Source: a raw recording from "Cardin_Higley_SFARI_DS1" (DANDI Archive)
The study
MeCP2 regulates gene expression; its loss causes Rett syndrome and its excess causes MECP2 duplication syndrome. The authors imaged the neocortex of awake, head-fixed control, MeCP2 knock-down and MeCP2 overexpression mice to compare large-scale activity.

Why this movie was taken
It is one of many sessions, from the CRISPR MeCP2 knock-down group; this excerpt was not chosen for its content. Dorsal neocortex, both hemispheres from above, is imaged widefield with GCaMP, brighter with pooled neural activity; the authors corrected for blood flow. Left: fluorescence. Right: dF/F against each pixel's mean in this clip, -3.5% (black) to +4.9% (white), so grey levels are relative. Midline and rear-vein changes are likely residual blood signal; mottling is noise. 200 frames, 0 to 59.7 s, 0.3 s apart, each averaging 3 raw frames (10 Hz); spatially smoothed. No motion or bleaching correction by the preparers. Scale not recorded; orientation may be rotated or mirrored. No stimulus listed. Wheel running (2 s bins): about 8-12, 16-24, 36-44 and 48-60 s, otherwise none; face movement is high in much of these periods and lowest at 0-2 and about 26-32 s.

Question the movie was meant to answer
How does cortical fluorescence vary over space and time, and does it relate to running or face movement?

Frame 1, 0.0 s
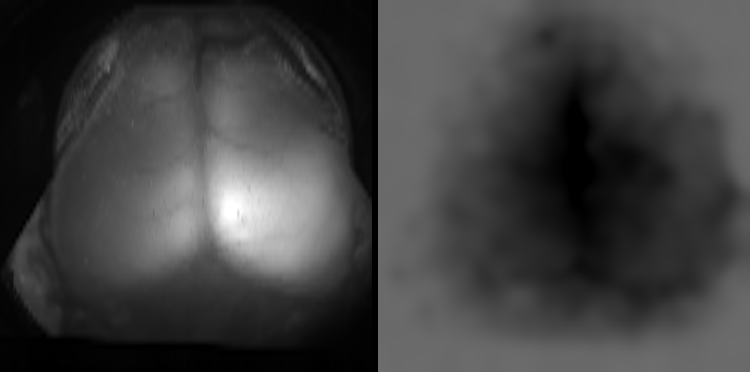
The dorsal neocortex of an awake mouse lies under the camera, with its two hemispheres meeting at the midline beneath the superior sagittal sinus. The narrower end is probably frontal motor cortex; the broad end, bounded by the rear veins, would hold visual and retrosplenial areas, with somatosensory cortex between and to the sides. When neurons fire, calcium enters and GCaMP brightens, so each patch pools activity from many cell bodies and neuropil. In other mice, arousal and movement raise this signal broadly through neuromodulatory and thalamocortical input, and callosal axons help keep the hemispheres in step. MeCP2 knock-down may disturb that coordination, but one animal without a control cannot show it.

The cortex starts in a low state: dF/F sits below the clip mean across both hemispheres, with no active patch standing out. This fits a mouse that is not running and whose face is nearly still, so arousal drive is probably weak, although blood volume or slow baseline drift could also contribute. The deepest dip follows the sinus and probably reflects blood more than neurons. One posterior hemisphere is far brighter in raw fluorescence but not in dF/F, so that asymmetry probably reflects uneven GCaMP expression or illumination rather than stronger firing.

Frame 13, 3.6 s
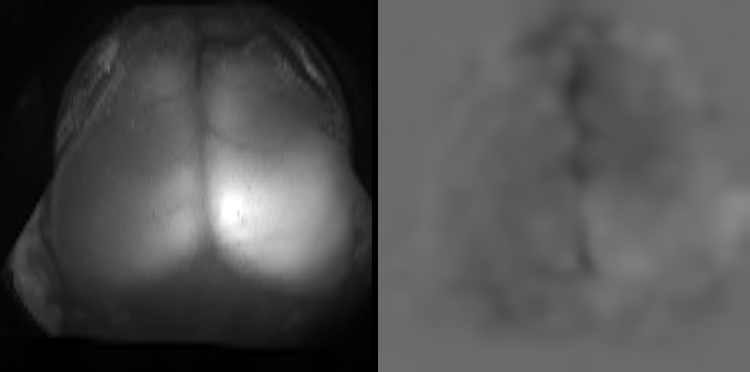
The cortex leaves its low state, and most of the change is fast. Both hemispheres stay low through about 1.2 s and lift slightly by 2.4 s. They then rise together to near the clip mean by 3.0 s. A jump this abrupt makes slow baseline drift a poor explanation for the earlier low. The mouse is not running yet, but the period of lowest face movement ended at about 2 s, so a small rise in arousal or facial movement probably recruited the cortex. In other mice, cholinergic, noradrenergic and thalamic inputs spread widely enough to raise both hemispheres at once. Timing alone does not prove that link.

By 3.6 s the recovery is uneven: posterior and lateral cortex of one hemisphere, probably including visual areas, sits slightly above the mean, while its more central and anterior cortex lags just below. This difference is small. The sinus also brightens but stays lowest, so blood probably contributes part of the shared change.

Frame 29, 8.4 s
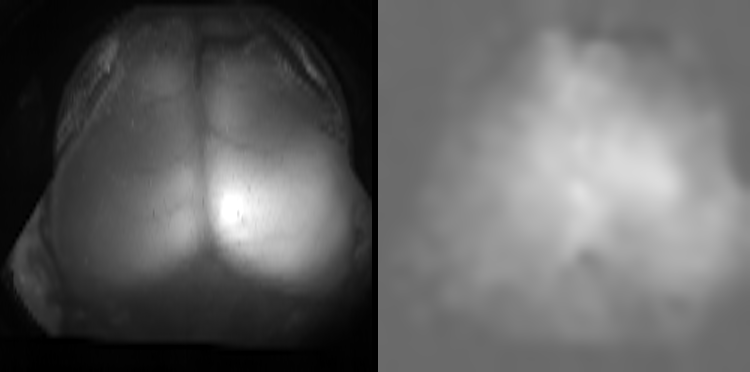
The cortex now enters a broad active state as running begins. The recovery at 3.6 s was brief: both hemispheres sank again by 5.1 s although face movement stayed raised, partly recovered by 6.0 s and remained below the mean through 7.8 s. Central cortex of the brighter hemisphere then climbs about 3% of its fluorescence in a single 0.3 s step, and both hemispheres are well above the mean at 8.4 s. The wheel averages 0 cm/s until 8 s and 24 cm/s after it, so the rise falls at or just after running onset. In other mice, cholinergic and noradrenergic axons across dorsal cortex become active slightly before walking (PMC10238096), a plausible drive beside motor commands and sensory feedback.

Activity is strongest in central cortex of one hemisphere, probably somatosensory or sensorimotor, and along the midline; the other hemisphere rises about 60% as much. That imbalance may be neural, but weaker GCaMP against background light could also dilute the dimmer side's dF/F. A local rise this fast, with the rear venous junction and the tissue behind it lagging, fits calcium. Blood leaving cortical vessels could still contribute, since widefield GFP, which senses no calcium, also responds at running onset in other mice (PMC12119086).

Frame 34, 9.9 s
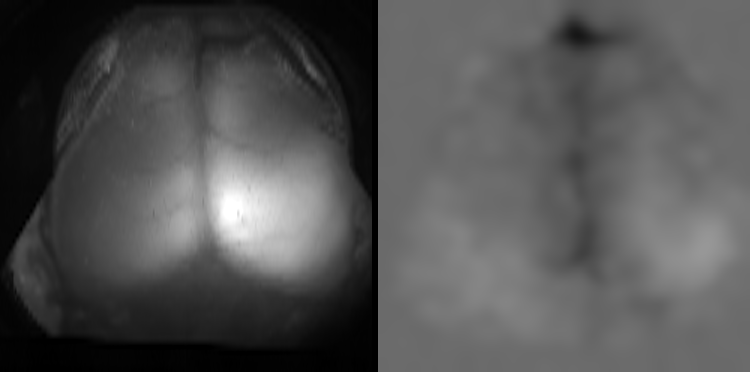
The broad activation proves to be a transient at running onset, lasting about 1.5 s. Its emphasis moves backward: central cortex leads at 8.4 s, then posterior-lateral cortex of one hemisphere, probably visual, overtakes it and peaks at 9.0-9.3 s. In other mice, locomotion increases visual cortical responsiveness through arousal and motor-related inputs, which may explain this order, although the nearby rear vein flares at the same moment. A weak posterior-lateral signal persists at 9.9 s.

The strongest change is probably not neuronal. The rear midline, where large veins meet, flares from 8.7 s, about 0.6 s after the cortex rose, and by 9.6 s the signal traces the sinus and a side branch resembling a vein, so blood likely dominates there. Most cortex then falls to near its mean in 0.3 s while the sinus drops below it and the tissue behind the rear veins falls too. Such a synchronous fall may be too fast for calcium decay alone.

The wheel slows from an average of 24 cm/s in this bin to 13 cm/s in the next, so a pause or slowing could explain the fall as readily as adaptation. In other mice, noradrenergic axons fire mainly at movement onset while cholinergic axons stay active (PMC10238096), so a brief onset component is expected.

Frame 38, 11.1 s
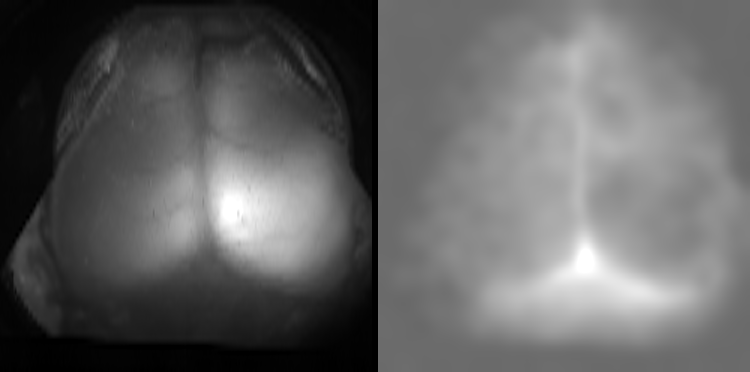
The posterior-lateral cortex of both hemispheres, probably visual, activates again within the running period. At 10.2 s it forms two roughly mirrored patches while frontal cortex beside the midline also brightens, and medial posterior cortex of one hemisphere, perhaps retrosplenial, stays low. The pairing fits shared thalamic or arousal drive and callosal coupling, and makes the one-sided emphasis at 9.3 s look less like a fixed imbalance. The patches weaken by 10.5 s and largely merge into the background by 10.8 s, so activity during this running bin fluctuates rather than simply ending after onset, as I suggested at 9.9 s.

A different process then dominates. The rear veins brighten first along one branch, from 10.5 s, and by 11.1 s both branches, their junction and the sagittal sinus flare. This venous pattern suggests changing blood volume or brain displacement, perhaps linked to running effort. Most cortex rises with it, so that modest, diffuse increase cannot be credited to neurons alone.

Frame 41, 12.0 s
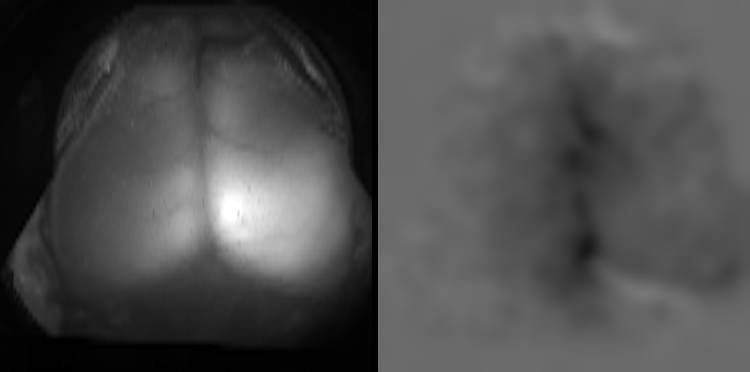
The cortex and its large veins swing together from a high to a low state, and the shared timing suggests that blood flow dominates. The venous flare and the diffuse cortical rise both strengthen through 11.4 s. By 11.7 s most cortex is only slightly above its mean, and by 12.0 s the sinus and medial cortex are well below it. Lateral cortex of the dimmer hemisphere stays near the mean.

In other mice, most dural vessels constrict during locomotion (PMC4181491), and large veins draining to the sagittal sinus lose haemoglobin early in a bout before filling again (PMC11931294). The same could happen here: veins that empty let more fluorescence escape, then absorb more light as they refill. The cortex and window do not shift measurably sideways, so bulk in-plane brain displacement cannot explain swings this large. A bright line persisting along one rear branch beside the dark junction could still reflect a local change in vessel width or depth.

The cortical dip may include falling activity as running ends near 12 s, but the running bins are too coarse to align them, and a similar drop occurred at 9.9 s within the running bin. No distinct cortical patch is active now.

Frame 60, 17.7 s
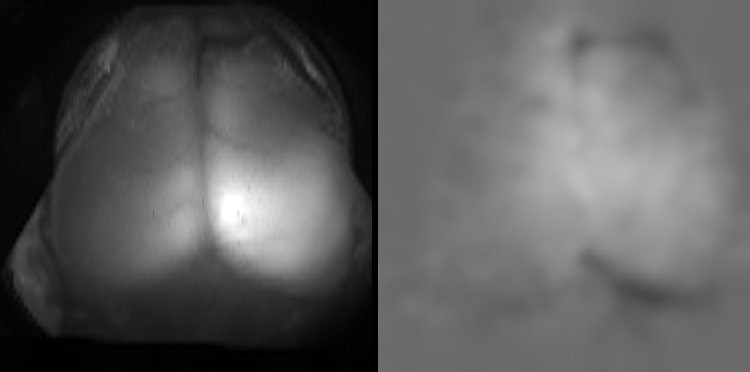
Cortex moves from a post-running trough through a vein-dominated pause into another broad active state. Both hemispheres and the veins reach their lowest at 12.3 s as running stops. The dimmer hemisphere is near its mean by 12.9 s, while posterior and medial cortex of the brighter one, probably visual and retrosplenial, lags and largely recovers by 13.8 s. At 15.0 s the sinus, rear veins and a side branch darken sharply, probably from greater venous blood volume. Because this falls in a non-running bin, running effort, as I suggested earlier, cannot be the only cause of the venous swings. The rear junction then brightens at 16.2-16.5 s while cortex stays near its mean, so the veins can also change without the cortex.

Cortex begins to rise at 17.4 s and is strongly active at 17.7 s in central and medial areas, with the same hemispheric emphasis as at 8.4 s. The wheel averages only 5 cm/s over 16-18 s and 20 cm/s after it, so running probably starts near this rise; which came first stays open. The rear veins and a frontal vein now darken while cortex brightens, unlike their shared flare at 11.1 s, so neural calcium probably contributes.

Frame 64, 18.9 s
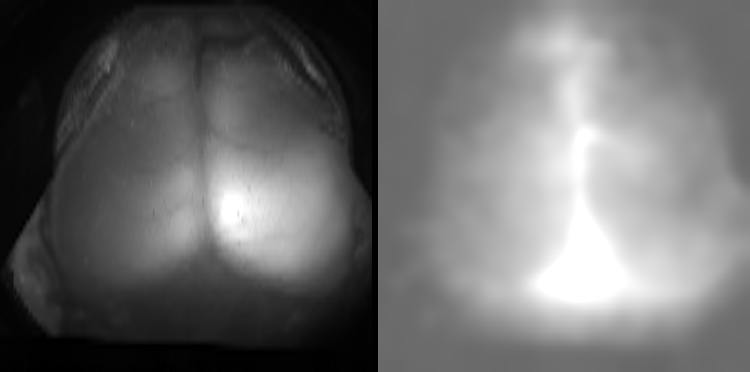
Blood or brain displacement now overtakes the cortical activation. At 18.0 s the two still diverge: central cortex of the brighter hemisphere, probably somatosensory, strengthens slightly while both rear venous branches and their junction darken further. This supports some calcium signal alongside greater venous blood volume or displacement. The veins recover by 18.3 s, and by 18.6 s the sagittal sinus and both hemispheres brighten together. At 18.9 s the sinus and rear junction flare strongly.

A vessel swinging from dark to very bright in 0.9 s probably empties or shifts: less blood absorbs less light, so more fluorescence escapes. Tissue behind the rear veins brightens too, which cortical firing would not explain. Running may drive this through pressure changes, as I guessed earlier, but here the sinus leads and the rear junction follows, unlike at 11.1 s. Cortex may remain active beneath, but its increasingly even, bilateral rise can no longer be read as neural recruitment alone.

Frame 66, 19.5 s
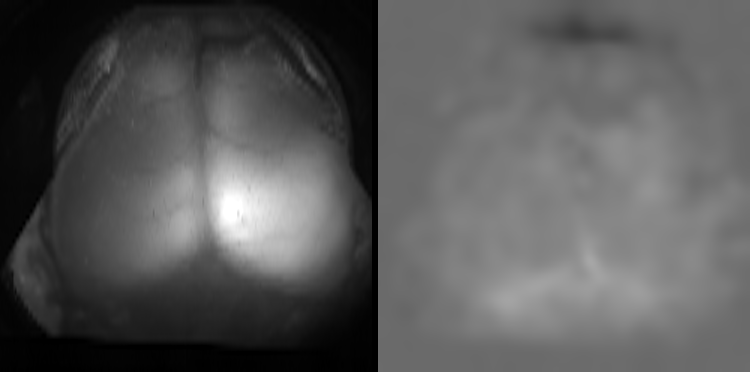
The large veins probably refill, ending the flare while the mouse is still in a running period. The rear junction loses over half its excess by 19.2 s, when the sinus has dimmed to a thin bright line; the sinus and cortex fall in two roughly equal steps, and by 19.5 s the sinus nearly matches the surrounding cortex. Because both hemispheres drop in step with the vessels, blood explains much of the even rise at 18.9 s.

Cortex settles about 1% above its clip mean instead of sinking below it as at 12.0 s. Because that mean includes the low rest periods, this is still well above the resting level, and modest running-related activity may persist, but no distinct patch stands out.

The front of the brain now does the opposite of the rear: a band resembling a transverse frontal vein loses its brightness by 19.2 s and turns dark across the midline by 19.5 s, while the rear branches stay faintly bright. The brain shows no measurable front-to-back shift, so uneven filling of frontal and rear veins explains this better than displacement.

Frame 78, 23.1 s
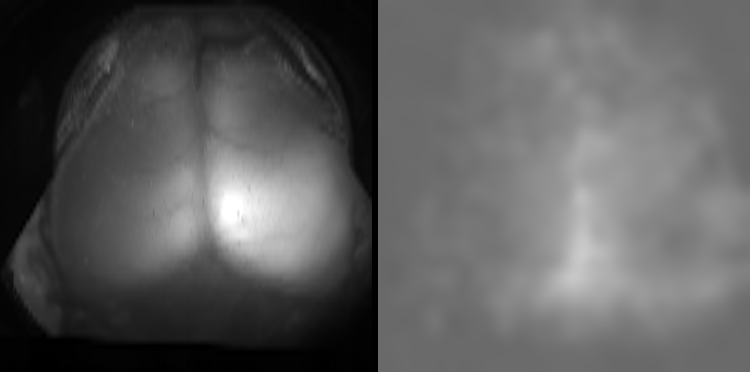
During continued running, cortical activity stays modest and shifts in place, while the large veins mostly keep an emptied state. The sagittal sinus is bright along its length by 20.1 s and flares with its side branch and the rear veins at 21.3 s, so the return at 19.5 s was only a brief dip. The state then lapses: by 22.8 s the sinus is close to the surrounding cortex and the rear junction is near its mean, before the posterior sinus and junction brighten again at 23.1 s. The dark frontal band is gone by 20.1 s.

Frontal cortex on both sides of the midline, probably secondary motor, stands out at 20.7 s, when the rear veins are faint, and peaks at 22.2 s. That peak coincides with a bright anterior sinus, so frontal activity is possible but light from the neighbouring vessels could supply much of it. The broad rise at 21.3 s follows the vessels and is less trustworthy.

Posterior-lateral cortex of the brighter hemisphere, probably visual, lags the rest of cortex from about 20.7 s and dips below its mean at 21.9 s while the sinus stays bright. Reduced firing could explain this, as could local blood inflow.

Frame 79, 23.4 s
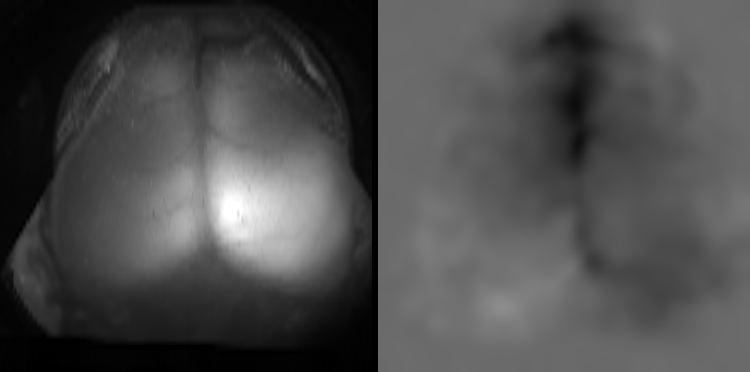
The large veins abruptly refill, reversing the brightening seen at 23.1 s. Within 0.3 s the sagittal sinus goes from bright to dark. The reversal is strongest in its anterior half and in the transverse frontal vein, whereas at 23.1 s the brightness was greatest at the rear. Greater venous blood volume would absorb more light, and it fits this vessel-shaped change better than firing does.

Much of cortex on both sides falls modestly below its mean, so falling activity cannot be separated from blood. Posterior cortex does not fall evenly: it stays slightly above its mean in the dimmer hemisphere but drops in the brighter one, around its recently dim posterior-lateral area, probably visual cortex. No sideways or rotational shift is measurable, so a one-sided loss of activity or local blood inflow is more likely than displacement.

As at 12.0 s, the drop comes near the end of a running period, when the wheel has slowed to an average of 6 cm/s, perhaps as effort changes; the 2 s bins cannot confirm this.

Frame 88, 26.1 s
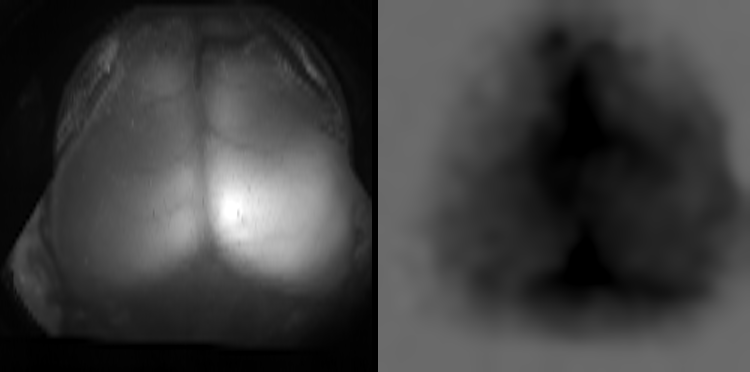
The cortex sinks into a broad low state after running ends, as facial movement approaches its quietest period. Both hemispheres fall well below their mean by 25.2 s and are still near their deepest at 26.1 s. This resembles the opening low state, so falling arousal and weaker neuromodulatory and thalamic drive probably contribute.

Blood probably adds to the dip. The sinus and frontal vein darken further at 23.7 s, but the sinus returns close to its surroundings by 24.3 s and the rear veins are faintly bright at 24.6 s, so that refilling was not yet lasting. The sinus and rear junction then darken again with the cortex, and the junction spreads into a wedge along both rear branches. Venous filling fits this; in other mice, dilation following activity can also outlast firing and dim fluorescence.

Throughout this reversal the brighter hemisphere stays low, from central to posterior-lateral cortex, while the dimmer one partly recovers by 24.3 s. The deficit is therefore broader than visual cortex: weaker activity in that hemisphere, local blood inflow or its larger dF/F range could each explain it.

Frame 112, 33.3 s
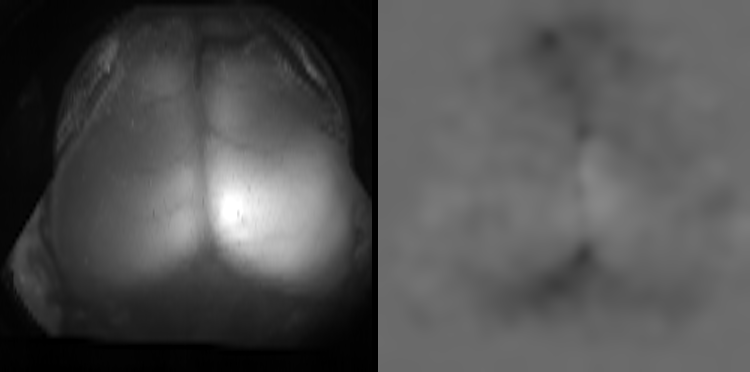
The cortex bottoms out and then climbs back to its mean while the mouse rests. Its lowest level, near -3% in central cortex, spans about 26.4-27.3 s, with the sinus and rear junction merging into one dark midline. Both hemispheres lift slightly at 27.6 s, hold there until 30.3 s, rise abruptly at 30.6 s, sag again by 31.5 s and reach the mean in another abrupt step at 33.3 s.

Much of this rise falls within the quietest face period and none of it during running, so neither behaviour explains its start. Two processes probably overlap. The slow drift over about 6 s, with the sinus narrowing to a thin dark line and the rear veins recovering last, fits blood volume falling after the running bout. The steps of about 1% within 0.3 s, like the one at 3.0 s, are too quick for that and suggest spontaneous cortical activity or brief arousals the face does not reveal.

At 33.3 s medial posterior cortex on both sides of the midline, perhaps retrosplenial or medial parietal, rises above its mean, most clearly in the brighter hemisphere. The rear junction and anterior sinus are still below theirs, which favours local activity over a venous flare.

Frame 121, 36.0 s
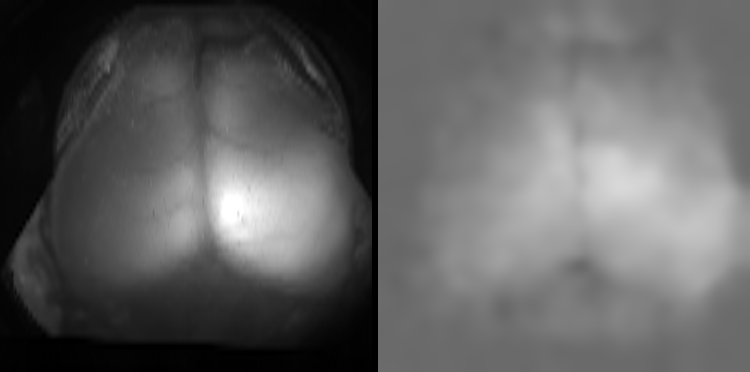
The cortex jumps from a renewed low state into a third broad activation near a running onset. Its recovery at 33.3 s did not last: the medial posterior patch weakens but still stands above the surrounding cortex at 33.9 s and is gone by 34.2 s, a life of about 0.9 s that suits a brief calcium event. Both hemispheres are then below the mean, the sinus and rear veins darken, probably through venous filling, and cortex stays low through 35.4 s.

The rise begins at 35.7 s, and by 36.0 s both hemispheres are well above the mean. Central-medial cortex of the brighter hemisphere is strongest, probably sensorimotor to medial parietal, with posterior-lateral and opposite medial cortex also active. Central cortex gains about 4% within 0.6 s, whereas the rear junction remains darker than the cortex around it and tissue behind it changes far less, unlike the venous flare at 18.9 s. That fits calcium.

The recurring pattern strengthens the link to running. Cortex is already above its mean in the last 0.3 s of a bin averaging 0 cm/s, so arousal or motor preparation may slightly precede the wheel, as neuromodulatory axons do in other mice (PMC10238096).

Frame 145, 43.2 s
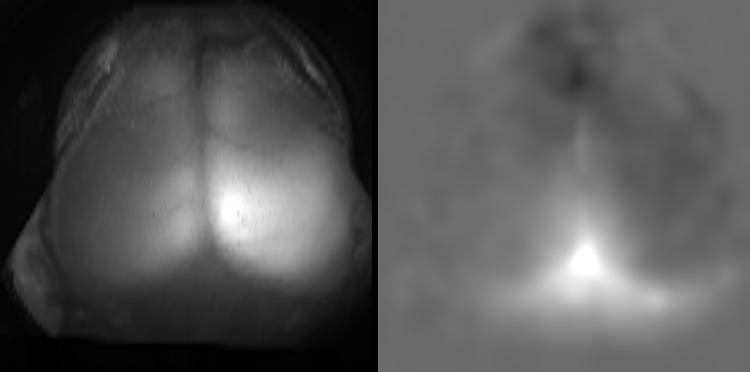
The cortex's running-onset activation spreads forward and backward, is overtaken by venous flares, and fades as the wheel slows. By 37.2-37.5 s it includes frontal cortex on both sides, probably secondary motor, while posterior-lateral cortex of the brighter hemisphere, probably visual, peaks as a distinct patch. The rear junction is still muted then, so calcium probably contributes, although the sinus brightens too. At 37.8 s the junction and posterior sinus flare strongly, about 1.8 s after the cortical jump; here too the rear flare trails the cortex, as in the earlier bouts.

Cortex weakens by 38.4 s and is about 0.5% above its clip mean at 39.6 and 40.8 s, still above its resting level. The wheel drops from 24 to about 10 cm/s over the same time, so the fading may follow slower running.

A second flare of the rear junction and sinus starts abruptly at 41.4 s, lifting tissue behind the veins and much of cortex, and stays strong at the junction until 43.2 s. Emptying veins explain this better than firing. By 43.2 s the frontal midline is dark and cortex, especially in the brighter hemisphere, falls below its mean. Similar front-rear opposition at 38.4 and 19.5 s, without any measurable front-to-back brain shift, points to uneven venous filling.

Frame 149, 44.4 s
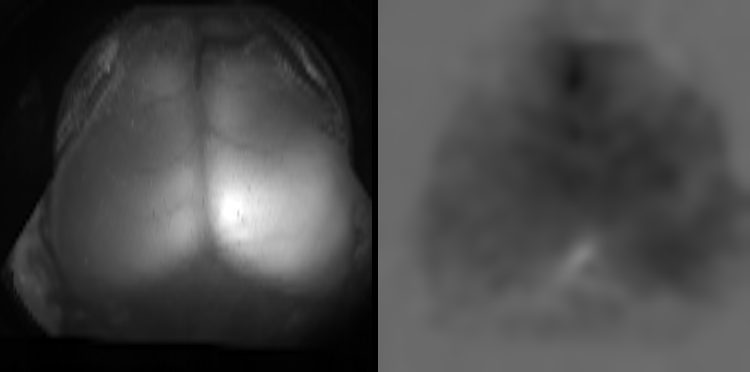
The cortex drops into a broad low state close to the end of the running bin, after the venous flare has largely drained away. The rear junction and both branches fade steadily from 43.2 to 43.8 s while most cortex changes little. Both hemispheres then dip by 44.1 s and sink well below their mean by 44.4 s. That lag suggests the cortical fall is not just the flare's reversal. Weaker arousal and motor-related drive as running stops would fit, as could blood filling cortical vessels, and the fall over about 0.6 s does not separate them.

The brighter hemisphere goes first: its central and posterior-lateral cortex, probably somatosensory to visual, are together nearly 1% below the mean by 43.5-43.8 s, while the opposite hemisphere is still at its mean. This repeats the one-sided low at the end of the previous bout.

A thin bright line survives along the rear branch of the dimmer hemisphere, the opposite branch to the one at 12.0 s, so the last vein to lose its brightness differs between bouts. The frontal midline is darkest only once the rear flare has gone; frontal venous filling probably contributes.

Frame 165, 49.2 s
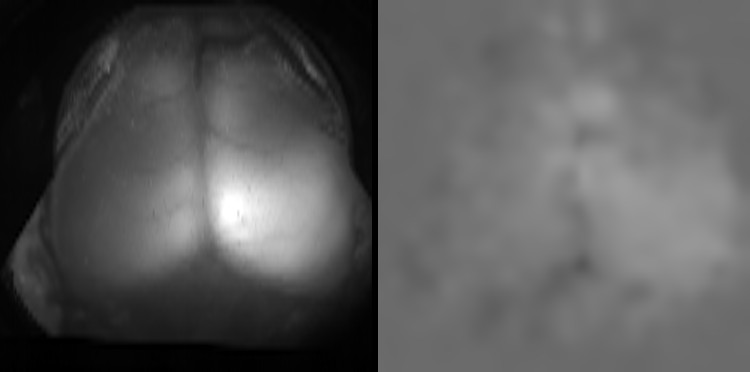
The cortex passes through a trough after running stops, recovers only in part, then begins to activate near the fourth running onset. Both hemispheres reach their lowest at about 45.3 s, centred on medial cortex. Over the next 1.2 s they regain more than half of the loss, faster than after the previous bout, so slow clearance of blood volume cannot explain it alone. The bright venous edge has vanished, and a dark arc along the rear veins suggests refilling.

At 46.2-46.8 s medial posterior cortex on both sides of the midline, perhaps retrosplenial, stands out from the darker cortex, reaching its mean at 46.5 s while the rear veins and anterior sinus stay below theirs. It repeats the patch at 33.3 s in place and duration, again without running, which makes a spontaneous local event more likely. Cortex sags again with the sinus by 47.7 s without having reached its mean elsewhere.

By 49.2 s central to posterior-lateral cortex of the brighter hemisphere, probably somatosensory and visual, rises above its mean, with a medial frontal patch and a weaker rise opposite. The sinus stays no brighter than neighbouring cortex and the rear junction stays darker, which favours calcium. The wheel averages only 3 cm/s over 48-50 s and 25 cm/s after it, so running probably starts late in this bin, and the order of cortex and wheel remains open.

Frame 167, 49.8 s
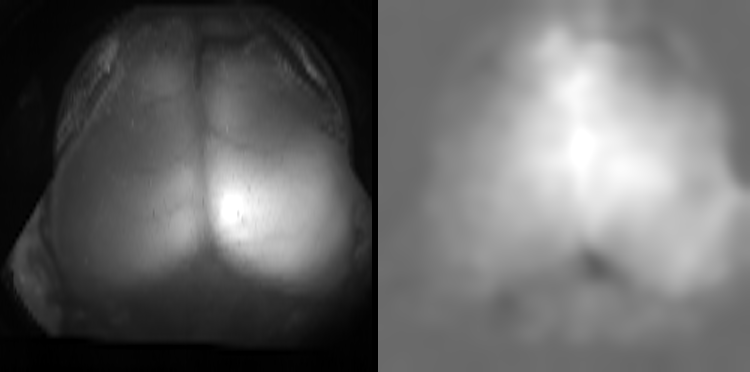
The cortex escalates into its strongest central activation so far within 0.6 s. By 49.5 s central cortex of the brighter hemisphere, probably somatosensory or sensorimotor, forms a distinct patch beside the sinus, while the sinus itself stays no brighter than its surroundings. Calcium entering firing neurons explains that local, off-vessel lead better than blood does. By 49.8 s medial and frontal cortex of both hemispheres, probably including secondary motor areas, has joined, with a weaker lateral rise.

The central emphasis recurs from the earlier running onsets, which fits a shared motor or arousal-linked drive. Callosal or thalamic input could then spread it across hemispheres.

The sinus is now brightest midway along its length, so emptying of that segment probably inflates the midline peak. The rear junction stays near its mean, and tissue behind it rises only slightly, which argues against a rear venous flare driving the whole response.

